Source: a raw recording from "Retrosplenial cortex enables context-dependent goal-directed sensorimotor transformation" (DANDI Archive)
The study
Thirsty head-fixed mice learn to lick for water within 1 s of a brief single-whisker deflection, but only while one of two background noises plays; licking after a tone is always rewarded. The authors ask how context changes the flow of cortical activity from sensation to movement.

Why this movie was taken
It is one of many sessions, here a control in awake mouse PB198 carrying a calcium-insensitive red protein (tdTomato, line inferred; the raw file had said jRGECO1a). Brightness changes reflect blood, movement or stray light, not calcium. One panel shows left dorsal cortex through the skull, without single cells: anterior right, lateral up, midline along the bottom; the top right corner is outside the brain. Grey is dF/F minus each pixel's 25th percentile in the clip, -1.8% (black) to +4.2% (white), without haemodynamic or motion correction. 100 Hz frames were averaged by 15 (0.15 s per frame; 0-29.85 s), so faster changes are blurred. Pink noise plays (whisker not rewarded). Whisker deflections: 2.9 s (first lick about 3.8 s, no water), 20.2 and 28.1 s (no lick response); no-stimulus trial: 10.5 s (no lick response). Other movements are not listed.

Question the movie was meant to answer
Without a calcium signal, does brightness change, where and when, and is any change related to the recorded events?

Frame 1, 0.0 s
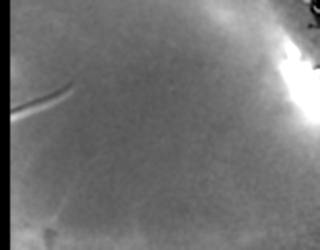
The left dorsal cortex of this awake mouse is a sheet of neurons, glia and dense blood vessels, seen through the skull. Whisker input normally reaches barrel cortex via brainstem and thalamus, then spreads to secondary somatosensory and motor areas, and the chain can end in licking. Active neurons also dilate nearby arterioles within about a second, and haemoglobin in the extra blood absorbs excitation and emitted light. Because tdTomato does not sense calcium, this mouse shows what blood, movement and stray light alone contribute, while pink noise tells it that the whisker goes unrewarded.

No listed stimulus has come yet; the first deflection is 2.9 s away. Most of the cortex sits fairly evenly just above its own low baseline, with no focal patch that would mark a local blood response. The anterolateral margin, however, exceeds the top of the scale, beyond +4.2%, and fades into the adjacent cortex. Its position along the brain's edge suggests light from outside or tissue movement, perhaps of the face, rather than cortical blood flow. A paired dark and bright line in posterolateral cortex suggests that a sharp border, probably a vessel or a skull feature, is slightly displaced, so the animal may already be moving.

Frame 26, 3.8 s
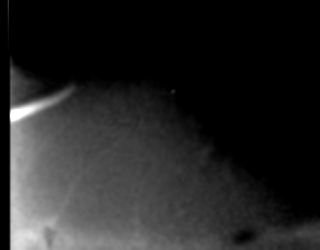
The mouse makes a false alarm: about 0.9 s after the whisker deflection it licks, although pink noise signals no reward. By the lick, signal over lateral and anterior cortex has fallen below -1.8%. tdTomato cannot report the sensory and motor activity behind this choice. Dilating arterioles would darken cortex more slowly and locally, whereas this loss crosses many areas and includes tissue outside the brain. Shading or altered stray light from facial or body movement is therefore more likely.

The anterolateral margin had already swung from bright to dark and back before the deflection, supporting the earlier doubt about a blood origin. About 0.25 s after the deflection it was dark again and lateral cortex followed by 3.5 s, so most of the change precedes the recorded lick, perhaps through preparatory movement.

The posteromedial cortex brightens in that same first step, from about +1% to above +4.2%, spreads along the midline and stays there until 3.6 s, as vessel-like lines running toward the midline brighten. Tissue displacement could do this. So could less blood: at the onset of running, draining and meningeal veins lose blood quickly, before cortical arteries fill (PMC11931294). Functional hyperaemia would darken them instead, and later.

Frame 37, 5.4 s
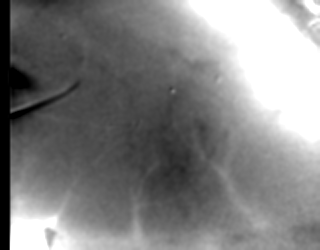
After the false-alarm lick, two kinds of change separate by their speed. The fast one is probably continued facial or body movement altering light and tissue position. Lateral cortex recovers from its darkness by about 4.6 s, as the anterolateral margin turns bright; the margin then falls below -1.8% at 5.0 s and passes +4.2% again between 5.1 and 5.25 s. Blood volume would hardly reverse that far in 0.15 s. The sharp posterolateral border also flips from bright to dark, which fits small shifts of the brain or skull under the camera.

The slower change is a diffuse dark patch in central cortex. It emerges at about 4.2 s, 1.3 s after the deflection and about 1 s after the movement-like changes began, and deepens to about 1 percentage point below its surroundings by 5.4 s, through the swings around it. This timing suits functional hyperaemia, with added haemoglobin absorbing light, although uneven illumination remains possible. The patch lies well anterior and medial to the expected barrel cortex, about where limb sensorimotor cortex should be, toward whisker motor cortex. Blood volume rises in limb cortex when mice run (PMC6893036), so body movement is a better guess than whisker input, though licking could contribute. The vessel-like lines dip at 4.8 s but are brighter overall by 5.4 s, so a slow vascular change may underlie the flicker.

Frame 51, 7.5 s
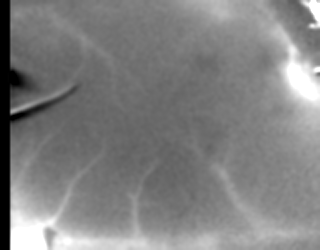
The slow darkening of central cortex now reverses, but not fully. The patch is still distinct at 6.2 s, about half its deepest contrast by 6.8 s and about 40% by 7.5 s. A rise within about a second followed by a decline lasting more than two fits a blood-volume response in which dilated vessels return toward resting calibre. Because it fades fairly steadily while the anterolateral margin shrinks by 6.5 s, spreads again at 7.2 s and contracts by 7.5 s, the two probably have different causes. The margin's renewed swing, with no listed stimulus, again points to unrecorded movement.

The vessel-like lines running to the midline reach their greatest contrast at about 6.1 s, roughly 0.7 s after the patch is darkest, then stay bright through 7.5 s whatever the margin does, and lack the dark flank of the posterolateral border. They are probably veins draining toward the midline sinus, lagging the patch as veins would: fresh, oxygen-rich blood may have washed out deoxyhaemoglobin, which absorbs red emission more than oxyhaemoglobin does, although reduced venous volume would look similar.

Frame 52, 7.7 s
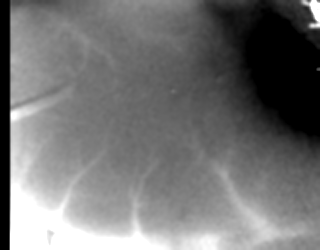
The mouse probably makes an abrupt, unprompted movement here, because the change is too fast and too widespread for arteriolar dilation and no listed stimulus is near. Within about 0.15 s the anterolateral margin drops from above +4.2% to below -1.8%, and the darkness spreads over adjacent cortex and tissue beyond the brain. Arterioles take far longer to dilate and cannot darken tissue across that edge.

In the same step, posteromedial cortex and the midline brighten and the posterolateral border reverses its bright and dark sides, so the brain or skull has probably shifted under the camera while facial or body movement changed the light. Central cortex brightens only slightly and its patch is still faintly darker than its surroundings, so the slow response has not finished.

The 3.1 s frame had the same pairing, a dark anterolateral margin with bright posteromedial cortex, which ties that brightening to movement. It may be displacement, or a quick squeeze of blood from midline veins as the body tenses; this movie cannot separate them. The presumed veins keep their courses and were bright before this step.

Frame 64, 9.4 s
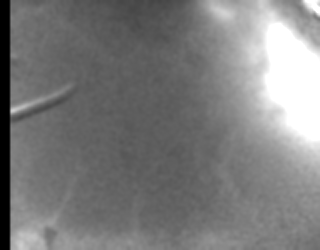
The brain probably settles back under the camera within about 0.3 s of the abrupt movement, while the face or body keeps moving. By 8.0 s the posterolateral border has reversed again, yet the anterolateral margin is still dark. The border then stays steady as the margin turns bright by 8.2 s, grows gradually, and expands sharply at 9.4 s. Brain displacement and margin light are therefore at least partly separate. With no listed stimulus, the margin more likely tracks unrecorded facial or body movement than cortical blood.

Central cortex still carries the end of its slow response. The same site as the patch stays about 0.3 percentage points darker than its surroundings at 8.4 to 8.7 s and about 0.2 at 9.3 s, so this is probably the tail of the earlier blood-volume rise rather than a new one.

The presumed veins flicker but fade over the same seconds, to about a third of their peak contrast by 9.3 s, and posteromedial cortex falls unevenly from between +2 and +3% at 8.0 s to below +2%. Such a shared slow decline favours a vascular recovery, in oxygenation or venous volume, over displacement alone.

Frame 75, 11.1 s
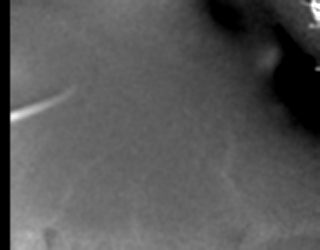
The mouse probably moves twice here, once before the no-stimulus trial at 10.5 s and once after it. At 9.9 s the anterolateral margin drops abruptly, turning partly dark with a small bright spot beside it, then a smaller bright margin returns by 10.1 s. The whole cortex dims almost uniformly in these steps and the posterolateral border gains a darker flank. Blood volume would hardly rise everywhere that fast, so a brain shift or a change in light is likelier. The cortex then brightens over about a second as the margin, briefly larger at 10.2 s, narrows.

By 11.1 s the margin has fallen below -1.8% and the border has lost its dark flank. No whisker moved and no lick response was recorded, so the darkening resembling that at 3.8 s needs neither; unlisted facial or body movement is enough. The slow patch after the false alarm has now faded into its surroundings, and no new one has formed, although 0.6 s is early for hyperaemia.

The presumed veins, visible at 9.8 s, fade by 10.1 s and partly return by 11.1 s, alongside these shifts. Oxygenation cannot explain changes this quick, although it may still explain the slower decline before them.

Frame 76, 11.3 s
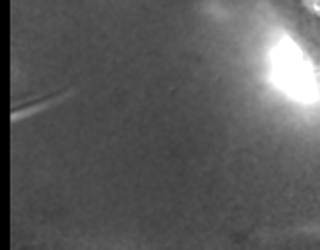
The mouse probably reverses the movement seen at 11.1 s, because within one 0.15 s step the anterolateral margin swings from below -1.8% to above +4.2%, a change of more than six percentage points. Blood volume cannot fall that far that fast, and no whisker deflection or lick response is listed. A smooth halo reaches into neighbouring anterolateral cortex, as scattered light from a moving face might. In a calcium-indicator mouse, such a halo could pass for frontal or orofacial motor activity.

In the same step posteromedial cortex and the midline dim, and the posterolateral border regains its dark flank, the reverse of the 7.7 s event. Brain displacement and margin light therefore changed together here, although they separated after 8.0 s.

The presumed veins almost vanish too, too quickly for a change in oxygenation. Displacement, lighting or a pressure-driven change in venous volume could do it, unlike the brightness that peaked near 6.1 s and faded over several seconds. Central cortex dims only diffusely, without a focal patch like that after the false alarm.

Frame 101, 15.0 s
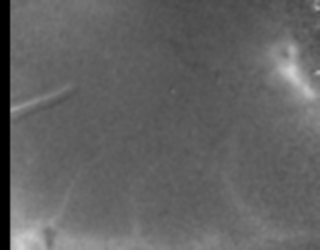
The mouse probably keeps moving its face or body without a listed stimulus or lick response. The anterolateral margin shrinks by 12.4 s, exceeds +4.2% again from 12.9 to 13.2 s, falls at once by 13.4 s and, after more flicker, stays widely below -1.8% from about 14.0 to 14.7 s before turning mildly bright at 15.0 s. The abrupt reversals are too fast and too large for blood volume.

Brain position seems to follow its own course: the posterolateral border looks alike at 13.8 and 14.4 s while the dark margin spreads, then swaps its bright and dark sides by 14.7 s with the margin still dark. Posteromedial cortex and the presumed veins brighten moderately by 15.0 s.

The quieter cortex shows a fainter rhythm. Since about 8 s, cortex and veins have dimmed and brightened together every 0.3 to 0.6 s, near 2.5 Hz and most strongly posteromedially. Resting head-fixed mice can breathe at this rate (PMC6893036), so breathing may be pulsing venous volume or moving the brain, though an undersampled heartbeat is possible.

Central cortex forms no focal dark patch 1.3 to 4.5 s after the no-stimulus trial. Movement alone therefore does not reliably reproduce the patch after the false alarm, although one trial cannot separate whisker input from licking.

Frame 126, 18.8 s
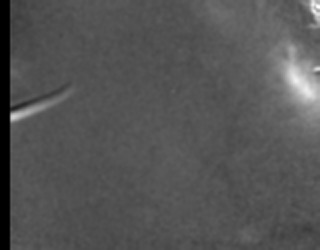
The mouse probably moves into a new posture, holds it for more than a second and a half, then moves abruptly again, with no listed stimulus or lick response. The anterolateral margin darkens at 15.8 to 16.1 s, exceeds +4.2% at 16.2 s and remains there until about 17.9 s. A plateau this long could pass for a slow blood response, but its one-step start and place at the brain's edge favour a change in light from the face or body.

The hold ends within one 0.15 s step. At 18.0 s the margin splits into a dark edge and a rounded bright spot, posteromedial cortex and the midline brighten, and a faint dark line appears across central-lateral cortex. The posterolateral border changes in the same step and then keeps strong bright and dark sides as the margin dims toward 18.8 s, so the brain has probably shifted and not returned.

The cortex dims widely at 18.1 s, most posteromedially. Part of this is the return from the 18.0 s movement, and part fits the rhythm of dimming that continues every 0.45 to 0.6 s, perhaps with breathing; it needs no slow blood change.

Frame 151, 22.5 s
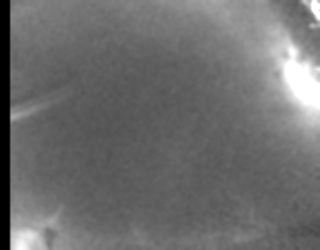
The mouse correctly withholds licking after the 20.2 s whisker deflection, but it probably still moves. It had already moved abruptly at 18.9 s, when the anterolateral margin went dark and posteromedial cortex brightened for one step. After the deflection the margin fades by 20.6 s and then exceeds +4.2% by 21.0 s, and the posterolateral border loses its dark flank between 20.6 and 20.7 s, so the brain shifts about half a second after the whisker, by reaction or by coincidence.

The cortex is dimmest at 20.7 s, most of all posteromedially, yet this is the deepest of a series of dim phases at about 19.8, 20.2, 20.7, 21.3, 21.8 and 22.4 s. The presumed veins turn dark in each of the last four and fade between them. This fits a rhythm near 2 Hz, perhaps breathing that fills veins or moves the brain, rather than one sustained response to the whisker.

Central cortex looks darker than its surroundings at 22.5 s only because lateral and posteromedial cortex have brightened; it has not fallen below its 18.8 s level. Without a patch like the one after the false alarm, whisker input alone seems less likely to explain that patch, and licking or movement more so, though this is one trial.

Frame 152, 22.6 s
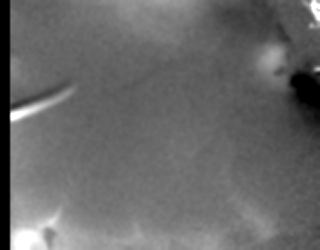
The mouse probably makes another abrupt movement, about 2.4 s after the whisker deflection it correctly ignored. Posteromedial cortex leads, having jumped from below zero to about +2% by 22.5 s; one step later the anterolateral margin falls from above +4.2% to below -1.8%, too far and too fast for blood volume. The posterolateral border gains much stronger bright and dark sides, and posteromedial cortex brightens further, so the brain or skull probably shifted while facial or body movement changed the light.

The shading is patchy: a rounded bright spot remains in cortex just inside the dark margin, and another area stays bright in lateral cortex. In a calcium-indicator mouse such spots could pass for local activation, but tdTomato cannot report it; uneven light from the moving face is likelier.

A faint dark line, probably a vessel, appears across central-lateral cortex, as it did at 18.0 s with the same rounded spot, which fits displacement better than sudden filling. Central cortex brightens slightly and now blends with its surroundings, so this trial still shows no focal hyperaemic patch.

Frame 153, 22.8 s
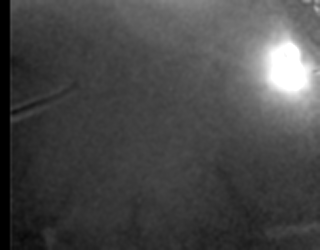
The mouse probably reverses the abrupt movement of 22.6 s, as it did at 11.3 s. Within one 0.15 s step the anterolateral margin rises from below -1.8% to above +4.2%, merging with the rounded spot just inside it, far too fast for blood volume. The spot therefore looks like part of the same movement-linked light change rather than a separate cortical response.

The brain also seems to shift back: the posterolateral border loses its strong bright side, the posteromedial brightening disappears and the faint central-lateral line fades. Most of the cortex, including its centre, dims diffusely while the margin brightens, so extra light across the whole field cannot be the cause.

The presumed veins turn from faintly bright to dark in this single step, to about the same darkness as in the dim phases since 20.7 s. They have probably returned to their place in that rhythm, by venous pulsation or by small brain movement, rather than filled anew. At 2.6 s after the deflection, the centre still forms no focal hyperaemic patch.

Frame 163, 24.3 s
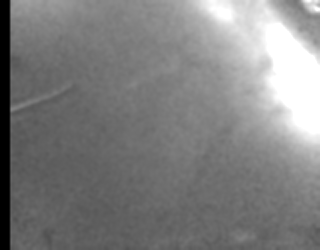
The mouse probably moves its face or body again, with no listed stimulus or lick response, while the rhythm in its cortex continues. The anterolateral margin shrinks toward the brain's edge by 23.1 s, stays small through 23.6 s, then spreads abruptly along the edge by 23.9 s, peaks at 24.0 s and partly retreats by 24.3 s, a pace that fits changing light better than blood volume.

The presumed veins are darkest and most continuous at 23.3 s, but this is one dim phase among those at about 22.8, 23.3, 23.7 and 24.2 s, when posteromedial cortex dims with them. A steady interval of about 0.45 s suits breathing, or a faster heartbeat sampled too slowly, and gives no reason to assume a lasting rise in venous blood.

Under this rhythm the cortex brightens from about 23.4 s, by about 1% at the centre and more laterally, and stays bright as the margin retreats, so it is not simply spill from there. Blood leaving after a movement could contribute, but the border also loses its dark side, so displacement or lighting remains possible. Through 4.1 s after the ignored deflection, the centre has formed no focal patch like that after the false alarm.

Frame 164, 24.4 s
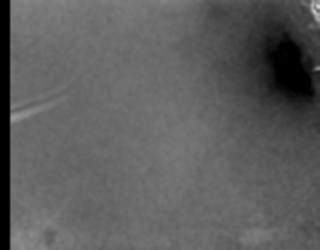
The mouse probably makes another abrupt movement, resembling those at 7.7 and 22.6 s, with no listed stimulus or lick response near it. Within one 0.15 s step the anterolateral margin falls from above +4.2% to below -1.8%, far too fast for blood volume. The bright spot in lateral cortex goes dark with it, so the two probably share a light source altered by the face or body. A dark halo reaches into anterior cortex, where a calcium-indicator mouse might seem to show suppressed motor activity.

The brain or skull probably shifts too: the posterolateral border changes from a single bright line into a dark line with a brighter medial flank, posteromedial cortex brightens slightly, and the faint central-lateral line vanishes.

Central cortex hardly changes, so the widespread brightening since 23.6 s survives the margin's full reversal. This strengthens the case that it is not spill from there, though blood loss and a more general lighting change both remain possible.

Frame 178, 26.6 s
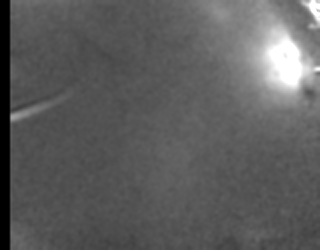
The mouse probably makes a slower movement of its face or body here, with no listed stimulus or lick response. The dark anterolateral margin largely recovers by 24.8 s as a small bright spot appears at its anterior edge. The spot grows through 25.8 s, spreads along the brain's edge above +4.2% by 26.3 s, then shrinks by 26.6 s to a compact spot over the area that was dark at 24.4 s. A local blood response would not travel and retreat this way; light altered by a moving face could.

The cortex loses much of its widespread brightening by 24.6 s, regains it by 25.8 s, and all the while dims and brightens regularly about every 0.45 s, most strongly posteromedially. A drop this fast favours lighting or displacement over the blood loss considered at 24.4 s. The regular part is probably breathing, at a rate measured in resting head-fixed mice (PMC6893036), although an undersampled heartbeat could also appear at this frequency.

The posterolateral border holds its form through 26.4 s, then becomes a single brighter line by 26.6 s, so the brain probably shifts late and separately. Central cortex forms no focal dark patch.

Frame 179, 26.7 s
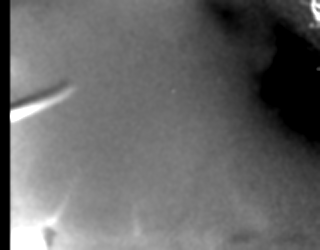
The mouse probably makes its most forceful movement since the false alarm, with no listed event to prompt it. Within one 0.15 s step the anterolateral margin falls from above +4.2% to below -1.8%, with darkness reaching well into anterior and lateral cortex, while the posteromedial corner rises above +4.2%. Blood cannot leave one end of the cortex and fill the other that fast. A shift or tilt of the brain or skull, with light altered by the moving face or body, would explain both.

The posterolateral border supports displacement, as its bright line thickens and gains a dark flank. The presumed veins brighten in the same step, especially beside the posteromedial corner, again too fast for oxygenation, though a sudden squeeze of venous blood by body tensing could add to it. The pattern resembles the 3.1 s frame, without a whisker deflection or lick.

Central cortex brightens by about 0.7%, whereas it hardly changed at 24.4 s, so it is not immune to these movements. Barrel cortex brightens by as much, however, so the effect is broad; the patch after the false alarm was darker than its surroundings, which a shared change does not explain.

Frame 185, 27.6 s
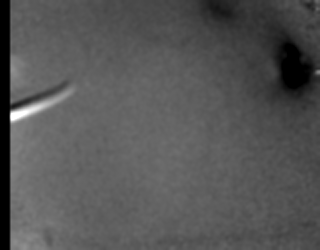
The mouse's forceful movement probably has two phases with different time courses: a brief shift or tilt of the brain, and a longer facial or body movement. By 26.9 s the posteromedial brightening and the presumed veins have vanished and the whole cortex has dimmed, too fast for blood to return. The posterolateral border thins briefly, then strengthens its bright and dark sides through 27.6 s, so the brain does not settle into its earlier position but probably moves to a new one.

The anterolateral margin recovers later. Its darkness first widens at 27.0 to 27.2 s across lateral cortex and tissue beyond the brain, then retreats to a compact dark spot by 27.6 s. That spot lies near the compact bright spot of 26.6 s, so this site probably responds strongly to changing light in either direction.

Central cortex brightens from 27.3 to 27.6 s as the darkness retreats, which favours lighting, though the same rapid rhythm as before could contribute, and a small blood change remains possible.

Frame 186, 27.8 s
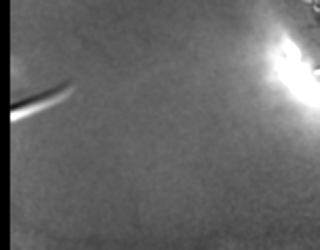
The mouse probably moves its face or body again just before the whisker deflection, with little further shift of the posterior brain. Within one 0.15 s step the compact dark spot at the anterolateral margin becomes a broad area above +4.2%, with a halo over anterolateral cortex, while the posterolateral border keeps nearly the same bright and dark sides. This is the clearest separation yet of margin light from brain displacement. A small sharp edge beside the margin does brighten and gain a dark flank, so tissue there may move locally.

Blood could not drain that fast, and the deflection is still about 0.3 s away, so the whisker did not cause this. In a calcium-indicator mouse, such a halo could pass for anticipatory frontal activity. The margin has not simply recovered from its darkness but overshot into a new swing, so the baseline for this trial is already disturbed.

Central and medial cortex dim slightly rather than sharing the brightening, and no focal hyperaemic patch is present before the deflection.

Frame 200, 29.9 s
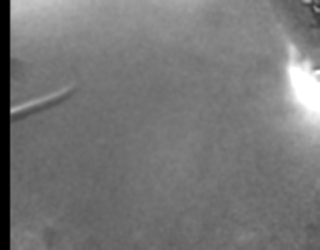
The mouse withholds licking after the 28.1 s whisker deflection, but its face or body probably keeps moving. About 0.4 s after the deflection, the anterolateral margin plunges below -1.8% and darkens neighbouring cortex, then is bright again by 29.0 s. One step later, at 28.65 s, the whole cortex dims by about 1%, posteromedial cortex by more than 3%, and the presumed veins turn dark. Blood volume would hardly rise everywhere in 0.15 s.

The brain probably shifts as well: the posterolateral border weakens from 28.5 s, swaps its bright and dark sides by 28.8 s and then holds. Both ignored deflections are thus followed after about half a second by a border shift and a dim cortex with dark veins, which could be a small withheld or startle-like movement. Abrupt movements without a stimulus end in similar dimming, as at 22.8 s, so coincidence is not excluded.

Posterolateral cortex brightens by 29.6 s, to about +2% at 29.9 s, although the border stays steady, and as it had at 22.1 and 24.0 s. Hyperaemia would darken it, so lighting or a small loss of blood is likelier; with a calcium indicator it could pass for late sensory activity.

Central cortex shows no focal dark patch, but the clip ends 1.75 s after the deflection, only shortly after the 1.3 s when the false-alarm patch emerged. That patch remains the best, unproven candidate for hyperaemia.

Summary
In the working cortex, whisker input spreads from barrel cortex to secondary somatosensory and motor areas and can end in licking, while active neurons dilate arterioles and haemoglobin absorbs more light. tdTomato cannot report the neuronal activity, so this movie leaves blood, movement and stray light.

Three kinds of change separate by speed. Abrupt steps probably come from movement: the anterolateral margin swings by several percentage points within 0.15 s many times (7.7, 11.3, 18.0, 22.6, 24.4, 26.7, 27.8 and 28.5 s among them), too fast and too large for blood volume, and the posterolateral border often changes sides. A fainter rhythm dims cortex and presumed veins together near 2 to 2.5 Hz, most posteromedially, probably with breathing, although an undersampled heartbeat is possible.

The slow change follows the false alarm (deflection 2.9 s, lick 3.8 s). Central cortex darkens from about 4.2 s, is about 1 percentage point below its surroundings at 5.4 s, keeps about 40% of that at 7.5 s and fades by about 10.5 s. The presumed veins are brightest near 6.1 s and fade over the same seconds. This course fits hyperaemia. No comparable patch follows the no-stimulus trial or the ignored 20.2 s deflection; the clip ends too soon after 28.1 s to judge.

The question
Partly answered. Brightness clearly changes without a calcium signal: by more than six percentage points at the anterolateral margin, above +4.2% in posteromedial cortex, repeatedly at the posterolateral border, and more weakly elsewhere. The strongest combined change accompanies the false alarm: within about 0.25 s of the deflection and before the lick, the margin darkens and posteromedial cortex brightens, staying off the scale until 3.6 s. Similar but briefer steps occur with no event nearby (7.7, 18.0, 18.9 and 26.7 s), so movement is enough. Both ignored deflections are followed after about half a second by a border shift, a dim cortex and dark veins (20.7 and 28.65 s), which may be a small reaction or coincidence. Three deflections, one lick and no movement record cannot settle event-locking. In another control mouse (PB197), a rewarded whisker lick brought the same early pattern, then a medial dark area and bright veins, so the false-alarm sequence is not unique.

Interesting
1. The central patch may be hyperaemia driven by body movement or licking more than by the whisker. It lies anterior and medial to barrel cortex, about where limb sensorimotor cortex is expected, and blood volume rises in limb cortex when mice run (PMC6893036). My confidence is low to moderate, from one trial here. Averaging many false alarms, correct rejections and spontaneous movements, with reflectance imaging at two haemoglobin-absorbed wavelengths, would test it.

2. Margin light and brain position seem partly independent: at 27.8 s the margin reverses while the border barely changes, and by 14.7 s the border swaps sides while the margin stays dark. I am fairly confident they separate, less so of the causes. Face and body video, image registration and better light shielding would test this.

3. The presumed midline-draining veins show a slow brightening after the false alarm and a rapid rhythm throughout. Washout of deoxyhaemoglobin could explain the first; venous emptying could also contribute, since draining and meningeal veins lose blood at the onset of running (PMC11931294). In another clip of a mouse listed as the same subject, bright veins accompany large changes without a recorded lick, which favours movement as the trigger. My confidence is moderate that the slow part is vascular and low on its mechanism. Registered oximetry with respiration, heartbeat and pupil recordings could decide.

